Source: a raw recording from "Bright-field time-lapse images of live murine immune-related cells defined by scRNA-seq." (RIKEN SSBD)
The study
The depositors filmed single live mouse cells in bright field, then isolated each with an automated cell picker and profiled it by single-cell RNA sequencing, which gave its type. One set covers three cell lines (T cell, leukemia, hematopoietic progenitor); another covers primary CD4+ T, CD8+ T and B cells.

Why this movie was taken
It is one of many in a collection pairing live images with sequencing-defined cell types, and was not chosen for any event. This cell was assigned to the leukemia line; the three lines were apparently imaged as a mixture (inferred from the file name). No treatment or control is recorded; medium, temperature and substrate are unknown. Single panel, greyscale transmitted light, one focal plane, Nikon Ti2-E, 20x objective. There is no reporter: brightness is optical contrast and depends on focus. 30 frames, 1 min apart, 0 to 29 min. The field is 32 x 32 µm, enlarged 4x to 0.08 µm per pixel, with fixed contrast and no frames dropped or averaged. The crop appears re-centred on the cell in each frame (inferred), so travel across the dish cannot be read. No structure is labelled.

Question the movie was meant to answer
No specific question is recorded; descriptively, do the cell's outline, shape and internal texture change over 29 min, and if so how and when?

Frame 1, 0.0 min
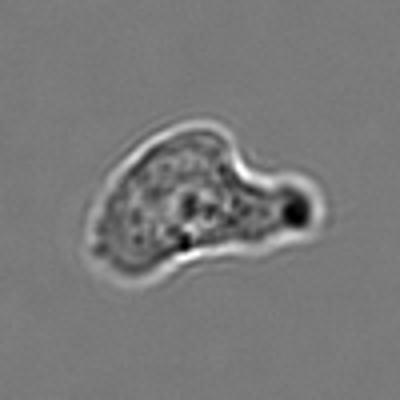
This is a single living mouse leukemia cell, a blood-lineage cell whose shape is set by the actomyosin cortex under its membrane. In other motile leukocytes, actin polymerisation pushes out a broad front, while myosin II squeezes the rear into a narrow uropod that often carries organelles behind the nucleus. The cell was later typed by RNA sequencing; with no treatment or reporter, the movie simply asks how its outline and interior behave over half an hour.

At the start the cell is already polarised rather than round. It stretches about 19 µm from a wide, smoothly curved body to a narrow process, with a sharp concave neck on one flank, so cortical tension and protrusion must differ around its edge. The continuous outline and lack of blebs suggest an intact, probably healthy cell. The broad end is plausibly the leading edge and the process a uropod, but one frame cannot give direction, and the process could instead be a protrusion.

Granules, probably vesicles, mitochondria or lipid droplets, crowd the mid-body and the base of the process. A dense spot fills the tip; it may be an organelle cluster, or just thick, rounded cytoplasm acting as a lens. The nucleus cannot be outlined with confidence.

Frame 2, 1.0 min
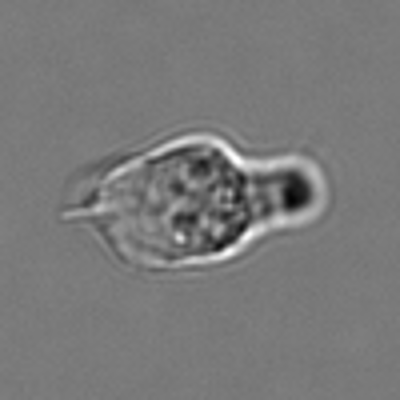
The cell is migrating broad end first, and its cortex has been remodelled at both ends. Measured against the fixed background texture, and assuming the stage held still, its body has advanced about 11 µm in this minute along its long axis, so the broad end is the front and the necked process trails. The smooth, bright-rimmed margin in front has given way to a tapered, low-contrast edge with faint veils, as expected if actin polymerisation is flattening it into a thin lamella. A straight spike about 3 µm long projects from it and seems to continue a little way inside. It is probably a filopodium-like actin bundle or a folded ridge of the sheet. A retraction fibre is less likely, because the spike lies well ahead of where the front stood a minute earlier.

At the rear, the one-sided notch has become a neck on both flanks, setting off a blunt knob that still holds the dark spot. Contraction by actomyosin could produce this, as in a uropod. Granules now crowd the body side of the neck, leaving the front paler, probably because it is thin and organelle-poor.

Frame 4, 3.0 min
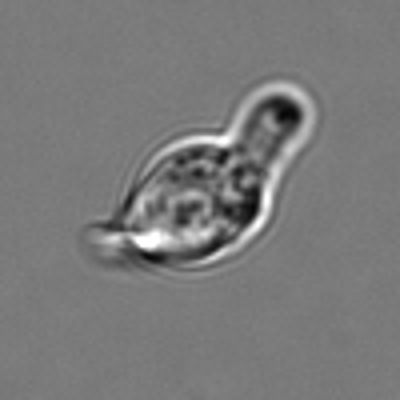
The cell keeps travelling front-first and bends its path, while its front cycles quickly between spreading and folding, which fits an actin-driven lamella only weakly held to the substrate. At 2 min the spike had gone and a faint, lobed sheet, about 5 µm deep and nearly free of granules, fanned out in its place. A minute later a narrow, high-contrast lip with a brilliant patch at its base has replaced the sheet, probably a ruffle lifted or folded out of focus. This favours the folded-ridge reading of the earlier spike.

Against the background the body advances 3-4 µm by 2 min and a further 13-14 µm by 3 min. Its path turns by about 45°, in step with the swing of the rear process and much of the body, so the cell is steering rather than pivoting in place. The rear process first shortened, then drew out into a smooth finger, probably as the trailing end lagged in the fast minute. The dark spot stays at the tip but shrinks as the finger lengthens, so rounded cytoplasm acting as a lens probably contributes to it. Most granules remain in the body, suggesting that the neck limits their entry.

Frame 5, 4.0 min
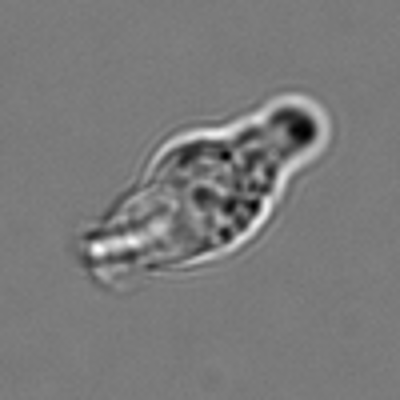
The cell is pushing its front out again while drawing its rear process into the body, as expected if actin-driven protrusion and rear contraction work together. The folded lip of a minute ago has become a broad, pale, tapering extension. A straight ridge about 6 µm long runs along it, with a thin curved flap beside it, so the new sheet is probably still partly pleated or lifted rather than spread flat on the substrate.

At the rear, the finger has shortened to a blunt knob and its base has widened into a sloping shoulder. Granules now sit in that shoulder, which supports the idea that the narrow neck had restricted their entry, though the base may simply have merged with the granule-rich body. Other granules crowd the rear half, leaving the front clear, probably because its actin meshwork excludes them. The tip's dark spot has enlarged and rounded as the finger shortened, consistent with a lens contribution, although an organelle cluster remains possible.

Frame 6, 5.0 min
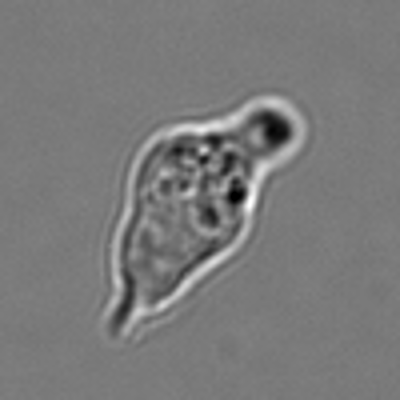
The cell keeps crawling front-first, and its body moves into the ground its pleated sheet had covered. Against the background the body advances 4-5 µm and both ends move with it, so the front has not pulled back even though the broad, pleated extension is gone. The body now tapers to a dark-cored process about 4 µm long, with only a faint veil beside it. Cytoplasm probably filled much of the sheet while the rest furled, though a new narrow protrusion or an edge stretched from a remaining attachment would look similar. Overall length has barely changed while the long axis has turned about 20°, so the cell turns as it travels rather than rounding up.

At the rear, the neck has tightened again around the knob, and the granules that sat in the shoulder now lie on its body side, probably squeezed forward by cortical contraction.

The front half stays finely textured and granule-free although its margins are now bright-rimmed and apparently thick. Thinness therefore explains the clear zone less well than I suggested; the nucleus may occupy part of it.

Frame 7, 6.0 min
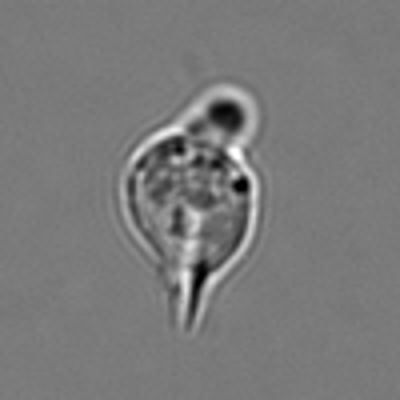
The cell has almost stopped advancing; it has shortened and rounded its body while its front stays gathered into a narrow process, as expected if cortical tension is outpacing spreading. It loses roughly 3 µm in length, its main body becomes broader, and its long axis turns another 25-30°. Against the background the front edge draws back by about 1 µm, the rear comes up by about 2 µm, and the body shifts mostly sideways, so here the cell does pivot as it contracts.

At the front, a bright ridge beside a dark wedge now runs from the process back to about the middle of the body, with a faint flap alongside. This favours a furled or pleated sheet over a new filopodium, although a fold pulled taut from a remaining attachment is also possible.

The rear knob has drawn closer to the body. Its neck is sloping on one flank and sharply notched on the other, so constriction is again uneven. Most granules remain on the body side, but a small dark patch now lies at the knob's base, perhaps an organelle entering. One compact, dark granule keeps its place near the flank, while the others rearrange or lose focus.

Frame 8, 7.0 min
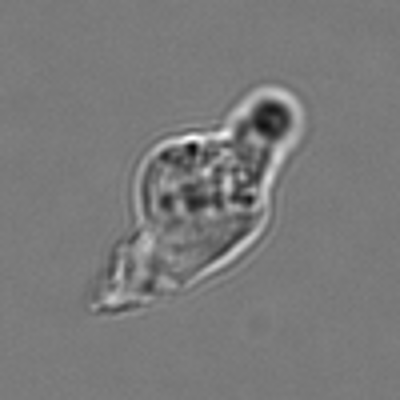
The cell has re-extended its front, so the shortening a minute ago was a brief phase of its protrusion cycle rather than the start of rounding up. The narrow process has opened into a broader, low-contrast sheet crossed by several ridges. This supports the furled-sheet reading, with actin probably pushing the membrane out while the sheet stays pleated and only partly attached. Overall length grows by about 3 µm and the long axis turns roughly 30°. One flank has straightened toward the sheet, as if pulled taut between front and body.

At the rear, the sharp notch has smoothed into a long slope, so constriction there has eased on that side. The small dark patch stays at the knob's base, and the knob's dark spot now has a paler centre, which could be lensing or internal structure.

Granules fill the rear half and end abruptly at mid-body. The finely textured zone ahead still excludes them, perhaps because it holds the nucleus or dense actin.

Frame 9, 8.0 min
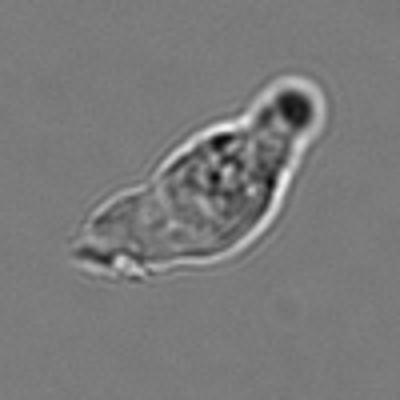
The cell has moved cytoplasm into its front, turning most of the pleated sheet into a smooth, thicker lobe about 5 µm long. The lobe has a bright rim and fine texture, and a shallow waist on one flank sets it off from the body. Actin probably pushed the edge out while cortical squeezing of the body drove cytoplasm in behind it; a sheet that simply unfolded or came into focus could account for part of the change. A folded remnant persists along one side of the front.

Total length is almost unchanged, but the body is slimmer and its flanks are smoother, so material has been redistributed rather than the cell stretched.

The granules' sharp mid-body boundary has broken up, and fewer dark ones are in focus, which argues against a fixed barrier there. At the rear, the small dark patch is now clearly separate inside the knob's base. The larger spot has lost its paler centre, so that feature was probably focus-dependent.

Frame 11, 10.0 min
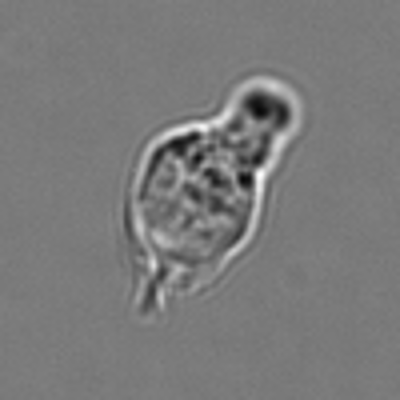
The cell has drawn its rear up behind a stalled front and then started a new sheet in a different direction, so the cytoplasm that filled the lobe did not commit it to one course. At 9 min the lobe has become a blunt, textured end and the cell is about 3 µm shorter. Against the background the front edge holds its place while the rear advances about 3 µm, so contraction probably pulled the trailing half forward rather than the lobe being taken back. Part of the bright rim dissolves into a ragged, thin edge. By 10 min the body had rounded and a faint new sheet fanned out beyond its curved margin, with a ridged fold along one side. The long axis turned about 25°, nearly all in the second minute, while the body moved only about 2 µm. Actin probably restarted protrusion beside the old site, though slipping on a small contact could also swing the cell.

At the rear, the knob has broadened, and dark granules now run through the neck into its base, so the neck restricts them only partly. The tip's dark spot is now bean-shaped, which fits clustered organelles better than lensing alone.

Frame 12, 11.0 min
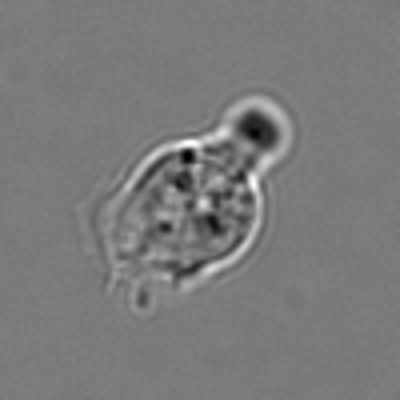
The cell has broadened its front and tightened its rear, as expected if actin now pushes along much of the leading margin while actomyosin squeezes the neck. The narrow ridged front has given way to a ragged margin roughly 10 µm wide, with a faint veil spreading onto the flank opposite the previous sheet and a short spike between them. The old fold is reduced to a rounded remnant about 2 µm long; it is probably the fold's tip, still joined by membrane too thin to see, though a detached fragment cannot be excluded.

At the rear, the knob is again round and sharply necked, and the granules that had entered its base are no longer visible there, probably squeezed back into the body. Its bean-shaped spot has merged into a smooth dark disc, so I overstated the case for organelles: lensing by a rounded, possibly lifted knob explains this well.

Discrete dark granules now lie farther forward, so the front's clear zone is not permanent, although focus may contribute.

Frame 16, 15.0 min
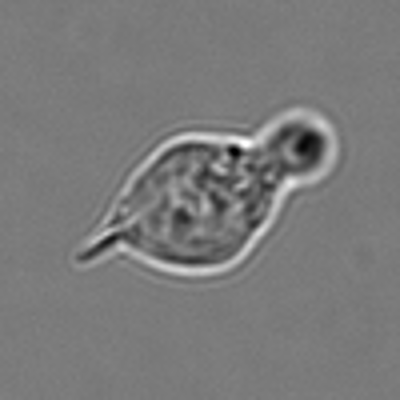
The cell has almost stopped travelling, and its front runs through two rounds of furling and one of spreading without settling on a direction. Against the background its body makes only 2-3 µm of net headway between 11 and 14 min. At 12 min a tapered ridge stood along one flank while a faint sheet fanned out on the other; by 13 min the ridge had gone and a thin veil curved around the front. The body then rounded to about 17 µm, before a straight rod appeared within the next minute, lengthening the cell to about 23 µm. In that last minute the front gains about 5 µm while the rear follows by less than 2 µm, so the rod is real forward extension. It continues into the body as a bright line, so it is probably another sheet furled or pulled taut, though an actin-bundled protrusion is possible. The long axis rocks back and forth by 20-30°, which with so little headway suggests pivoting.

At the rear, the neck opened, then tightened at 14 min with several dark patches inside the knob. Organelles therefore probably do enter it, and my lensing explanation was too strong. The earlier rounded remnant has vanished, favouring a fold that was reabsorbed.

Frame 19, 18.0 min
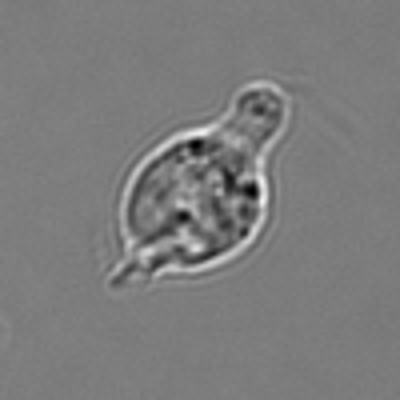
The cell breaks out of its pause and runs almost straight ahead, covering about 43 µm against the background in three minutes (roughly 8, 18 and 17 µm), with the rod's side leading and the knob trailing. Such speed is within what fast amoeboid leukocytes reach elsewhere, and it probably means that front protrusion and rear contraction are now well coupled. The rod thickens and bends at 16 min, then gives way to a blunt lobe by 17 min, with granule-poor cytoplasm behind it. By 18 min the body has rounded behind a short split process; with both ends advancing 16-17 µm in that minute, frames this far apart cannot show whether the lobe was withdrawn or simply filled. Ridges run from the process about halfway across the body, which supports a membrane fold lying over the cell rather than a rigid actin spike. The long axis holds steady, then turns about 20° as the body rounds.

At the rear, the round knob shrinks, then draws out into a finger with a wide neck, perhaps as the trailing end is dragged forward, and its dark spot fades. As at 3 min, this fits lensing plus a small organelle.

One dark mid-body spot persists throughout, possibly a nucleolus or a large granule, although at 18 min it meets the fold's inner end. Faint lines beside the finger may be membrane tethers, but they lie oblique to the path and could be unrelated.

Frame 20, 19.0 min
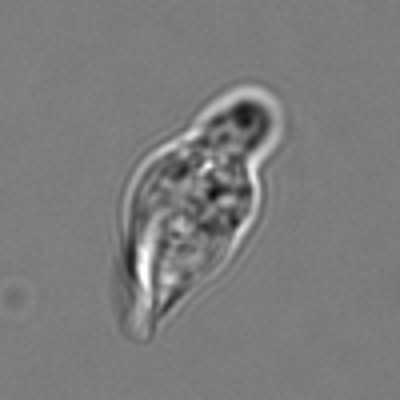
The cell re-extends its front while its body narrows, so the rounding at 18 min was another brief phase of the cycle. It lengthens by about 2 µm, and its long axis turns only 10-15°. The short split process has become a broad, tapering extension with fine-textured, granule-poor cytoplasm. A bright ridge about 10 µm long runs along one side, from the tip well into the body, with a thin flap beyond it. Actin probably drives the edge out while body contraction pushes cytoplasm in behind, leaving part of the sheet pleated over the cell.

At the rear, the finger has shortened into a broad, thick-rimmed knob, sloping on one flank and notched on the other. Several dark patches now run through its wide base, so organelles probably entered as the neck opened. The tip spot darkens again, consistent with added lensing.

The mid-body spot is no longer recognisable in its former place, which weakens my nucleolus suggestion; it may have been a granule or part of the fold.

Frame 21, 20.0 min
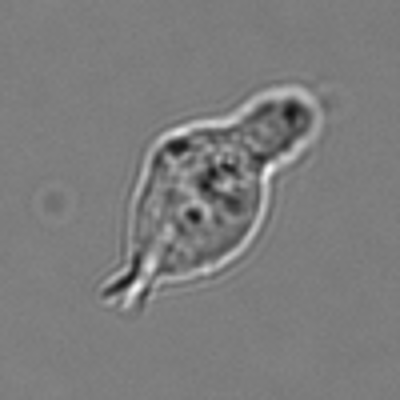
The cell advances another 6-7 µm, and its front outruns its rear, so the finger behind is drawn out rather than the front being taken back. Against the background the front gains about 7 µm and the rear about 5 µm, and the cell lengthens by 1-2 µm. The body becomes broader and rounder and the long axis swings back by about 15°. Cytoplasm has probably flowed forward into the base of the extension, leaving a forked process about 4 µm long like that at 18 min. The bright ridge still runs from one prong into the body, so the fork is probably the same membrane fold pinched at its base, though separate protrusions cannot be excluded.

At the rear, the knob has lengthened into a nearly parallel-sided finger with paler contents and a smaller tip spot, consistent with less lensing. A faint line leaves its tip and may be a retraction fibre. Fewer dark patches lie inside, so some organelles may have returned to the body or left focus.

A dark spot with a bright halo now stands in mid-body. It may be the spot lost at 19 min, probably a granule moving through focus, but its identity is uncertain.

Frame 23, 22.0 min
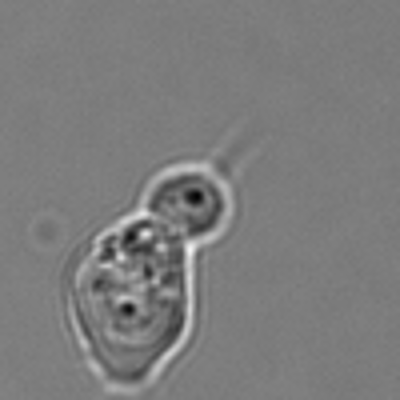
The cell pauses for a minute, then moves front-first again, with the knob trailing, as expected if protrusion ahead is coupled to contraction behind. By 21 min the forked fold has opened into a thin, ragged sheet while the body advances only 1-2 µm. A minute later a smooth, granule-free, tapering lobe fills the front, and the rear has been drawn up. Relative to an out-of-focus speck nearby, which keeps its place against the background texture, the knob advances about 6 µm and the front 4-5 µm in that minute.

The finger has rounded into a sharply necked knob as the cell shortens by 3-4 µm, with granules crowded on the body side. Faint lines leave the knob at 21 min, and a pair trails about 4 µm behind it at 22 min, probably retraction fibres still gripping the substrate; this supports a uropod.

The mid-body spot persists ahead of the granules, with curved contours around it. They could outline a nucleus with a nucleolus, partly reviving that idea, but diffraction rings could look alike.

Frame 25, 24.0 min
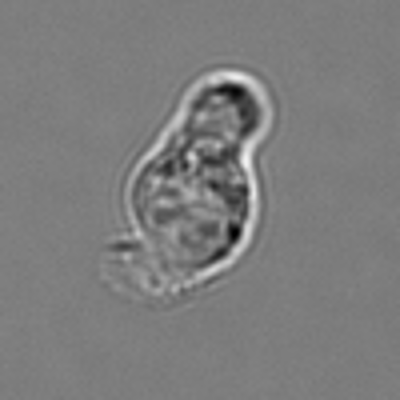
The cell keeps advancing front-first while changing which side of its front leads. Against the background its body moves about 9 µm by 23 min and about 8 µm more by 24 min, along a nearly straight path, with the knob following closely. That pace is plausible for fast amoeboid leukocytes elsewhere, and it strengthens the uropod reading.

The tapering lobe first narrows to a squared process with a ragged tip on one flank. Within another minute that process is gone, and a thin, pleated sheet with a short dark ridge spreads from the opposite flank. Because the front still gains 7-8 µm in that minute, the body has probably filled the old process while actin assembly restarted beside it. The long axis swings about 20° and back, with length near 19-20 µm.

At the rear, the paired fibres are gone by 23 min, probably released or left behind. The neck opens into a slope on one flank, and the knob's single dark spot gives way to patches and then a dark crescent, as organelles rearrange or focus shifts. The mid-body spot fades and is no longer distinct, leaving the nucleolus idea unsupported.

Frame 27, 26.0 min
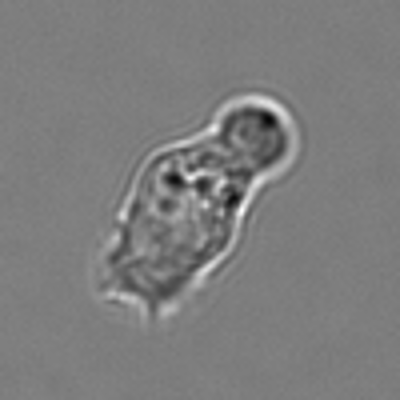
The cell now follows through on a protrusion: the sheet that started on one flank at 24 min spreads, and the body then travels and fills toward it. By 25 min the pleats have opened into a faint, smooth, rounded veil about 5 µm deep, the flattest lamella in several minutes, probably pushed by branched actin. A minute later the body has narrowed and finely textured, granule-poor cytoplasm occupies much of that region. Against the background the body advances about 3 µm and then about 6 µm, and its path bends toward the veil by roughly 50-55° over the two minutes. The long axis turns about 15° the same way in the second minute, so this is steering rather than rocking in place.

The front edge has already lost its smooth curve. It is squared and ragged, with a concave arc between two points, as if membrane were pulled taut between attachments while the rest withdrew or folded.

At the rear, the neck closes sharply by 25 min, leaving a round knob with paler contents and a dark rim patch. Granules gather on its body side, so contraction probably helped drive cytoplasm forward.

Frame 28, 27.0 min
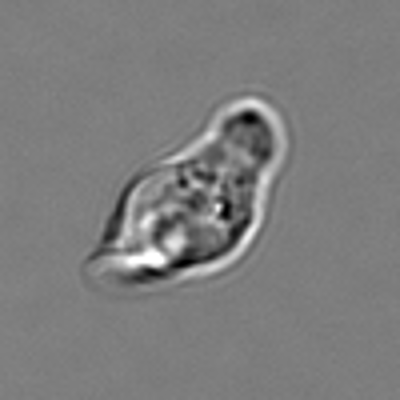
The cell carries on forward by about 6 µm while its ragged front sheet is gathered into a compact fold. Its path bends back by roughly 25°, so the turn begun at 26 min is only partly held. The squared edge and its concave arc are gone. In their place a dense, tapered lip lies obliquely across the front, with a brilliant patch at its base like the lip at 3 min. One of the two presumed attachments probably let go, and cortical tension furled the membrane toward the other; a freshly lifted ruffle is also possible. The other side of the front has rounded into a smooth, thick-looking margin. The long axis turns only about 5° toward the lip, with length near 20 µm, and the front gains ground even as it folds, so folding the sheet does not stop the cell.

At the rear, constriction has eased: the sharp notches have become slopes and the knob is narrower, joined to the body by a wide neck. The granules nevertheless stay on the body side, so an open neck alone does not bring them in within a minute. The dark patch remains at the knob's tip, which fits an organelle better than lensing by a rounded knob.

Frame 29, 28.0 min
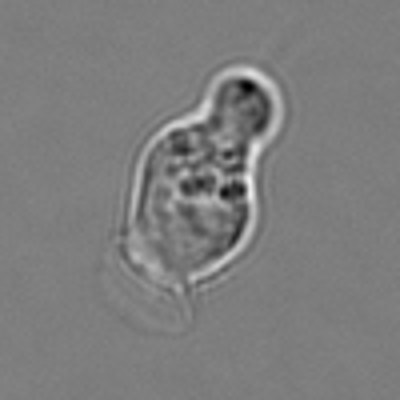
The cell has unfurled its front again while still advancing: the dense lip of a minute ago has opened into a faint, smooth veil about 4 µm deep and 7-9 µm wide. Such a quick return favours a folded sheet being re-extended, probably by actin assembly at its edge, over lost membrane. A curved ridge along one side and a pale patch at its base suggest that part is still pleated or thick. Against the background the body moves about 6 µm and the front edge 7-8 µm. The long axis swings about 20° away from where the lip lay, but the path bends only about 10°, so the body rocks around a fairly steady course.

At the rear, the neck has closed into notches on both flanks, rounding the knob to about 5 µm, probably by renewed actomyosin squeezing. Faint lines again trail a few micrometres behind it, probably retraction fibres like those at 22 min. The granules remain on the body side, ending near mid-body with fine-textured cytoplasm ahead. The knob's dark spot keeps its place at the tip through this change in shape, which further supports an organelle over lensing alone.

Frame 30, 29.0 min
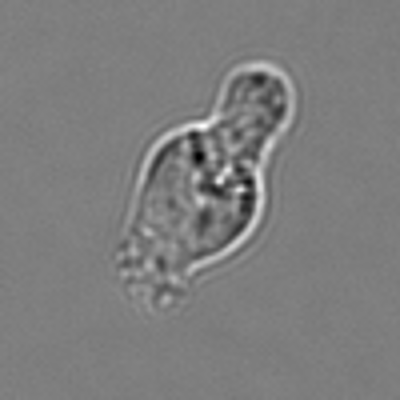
The cell ends the movie still crawling front-first, moving about 4 µm in this minute, with its front sheet crumpling while its rear relaxes. The smooth veil of a minute ago has become a shorter, knobbly fringe about 6 µm wide, with several small bumps and pits. Many small ruffles are probably lifting where one sheet had spread, although tiny blebs or fine folds from a partial withdrawal would look similar. Overall length stays near 22 µm and the axis barely turns.

At the rear, the knob draws out by 1-2 µm and its notches soften into slopes, as expected if constriction eases. Mottled contents now run through the neck, so organelles may be entering. The tip spot keeps its place but fades, so lensing probably adds to its darkness.

Granules have left one flank and packed into an oblique band, leaving a smooth, fine-textured region that reaches nearly to the neck. They may be wrapping around a nucleus that shifted rearward, but no nuclear edge is clear. Over 29 min the cell keeps its front-rear polarity while its front repeatedly rebuilds, and it ends about 140 µm from where it began after a path of about 160 µm.

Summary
This mouse leukemia cell migrates front-first for the whole movie, with a broad, repeatedly protruding front and a narrow, necked rear knob that trails and is probably a uropod. Measured against the fixed background texture, and assuming a still stage, it covers about 160 µm and ends about 140 µm from its start. It moves fast at 0-3 min (about 28 µm), nearly stalls at 5-14 min (1-3 µm per minute), runs about 43 µm almost straight at 15-18 min, and then keeps 1-9 µm per minute to the end. No molecules were labelled, but from other leukocytes the likely machinery is actin polymerisation at the front and actomyosin contraction at the rear. The front alternates between thin sheets (2, 13, 21, 25, 28 min), furled ridges or rods (3, 6, 15, 27 min) and cytoplasm-filled lobes (8, 17, 22 min), often switching within a minute. Several apparent withdrawals (5, 9, 20 min) are really the body or rear catching up with a front that holds or gains ground. The body repeatedly rounds (6, 10, 14, 18 min), then re-extends. The rear alternates between a round knob and a drawn-out finger, and granules mostly crowd the body side of its neck. The long axis rocks in place during the stall but turns with the path at 1-3 min and 25-26 min. Faint paired lines trail the knob at 22 min, and similar lines at 28 min, probably retraction fibres.

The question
Yes: outline, shape and internal texture all change, nearly every minute, without a lasting trend. The movie answers clearly for outline and shape: compare 0 min (smooth front), 6 min (rounded body with a furled process), 15 min (rod), 22 min (smooth lobe) and 29 min (crumpled fringe). Length varies from about 17 to 24 µm, and the front-rear arrangement persists. Although the crop follows the cell, travel can be recovered from the background; two T-cell-line cells in the same collection, measured the same way, end within 2-6 µm of their start, while two other leukemia cells also travel (roughly 60 and 120 µm). The movie answers only partly for texture. Granules redistribute, from rear crowding at 22 min to an oblique band at 29 min, and the knob's contents change, but one focal plane cannot separate movement from defocus. Neither the nucleus nor organelle identities can be established, and a few cells cannot represent a line.

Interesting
1. The front sheet furls and reopens within 1-2 min (2-4, 26-28 min), and the cell keeps advancing meanwhile. Weak substrate attachment could cause this, and crawling neutrophil-like cells do build free-standing sheets that need no surface template and can interleave (PMC5614560). I am fairly confident of the folding but not of its cause. Film actin-labelled cells every few seconds with interference reflection microscopy, on adhesive and non-adhesive coatings.

2. The rear neck may regulate organelle entry. Mottled contents pass through it at 10 and 29 min, but granules stay out at 27 min despite a wide neck, so width alone is not enough. Elsewhere, lysosomes move into the uropod of dendritic cells and activate myosin II there (PMC8184920), and endocytic vesicles gather in the uropod of B-leukemia cells (PMC9763939). Confidence is low to moderate here. Track labelled mitochondria and lysosomes in three dimensions, and relax myosin II with a non-phototoxic blebbistatin derivative. This would also identify the knob's dark spot, which may be an organelle, lensing or both.

3. The cell alternates between stalls and runs while its polarity persists, suggesting that a stable rear keeps the axis while front grip or coupling varies. In T cells, losing a stable uropod brings frequent turning (PMC2808253). Confidence is high for persistence, fairly high for the speed changes, low for mechanism. Film uncropped fields faster, label uropod proteins such as ezrin, and inhibit ROCK; then compare speed with each cell's sequencing profile.

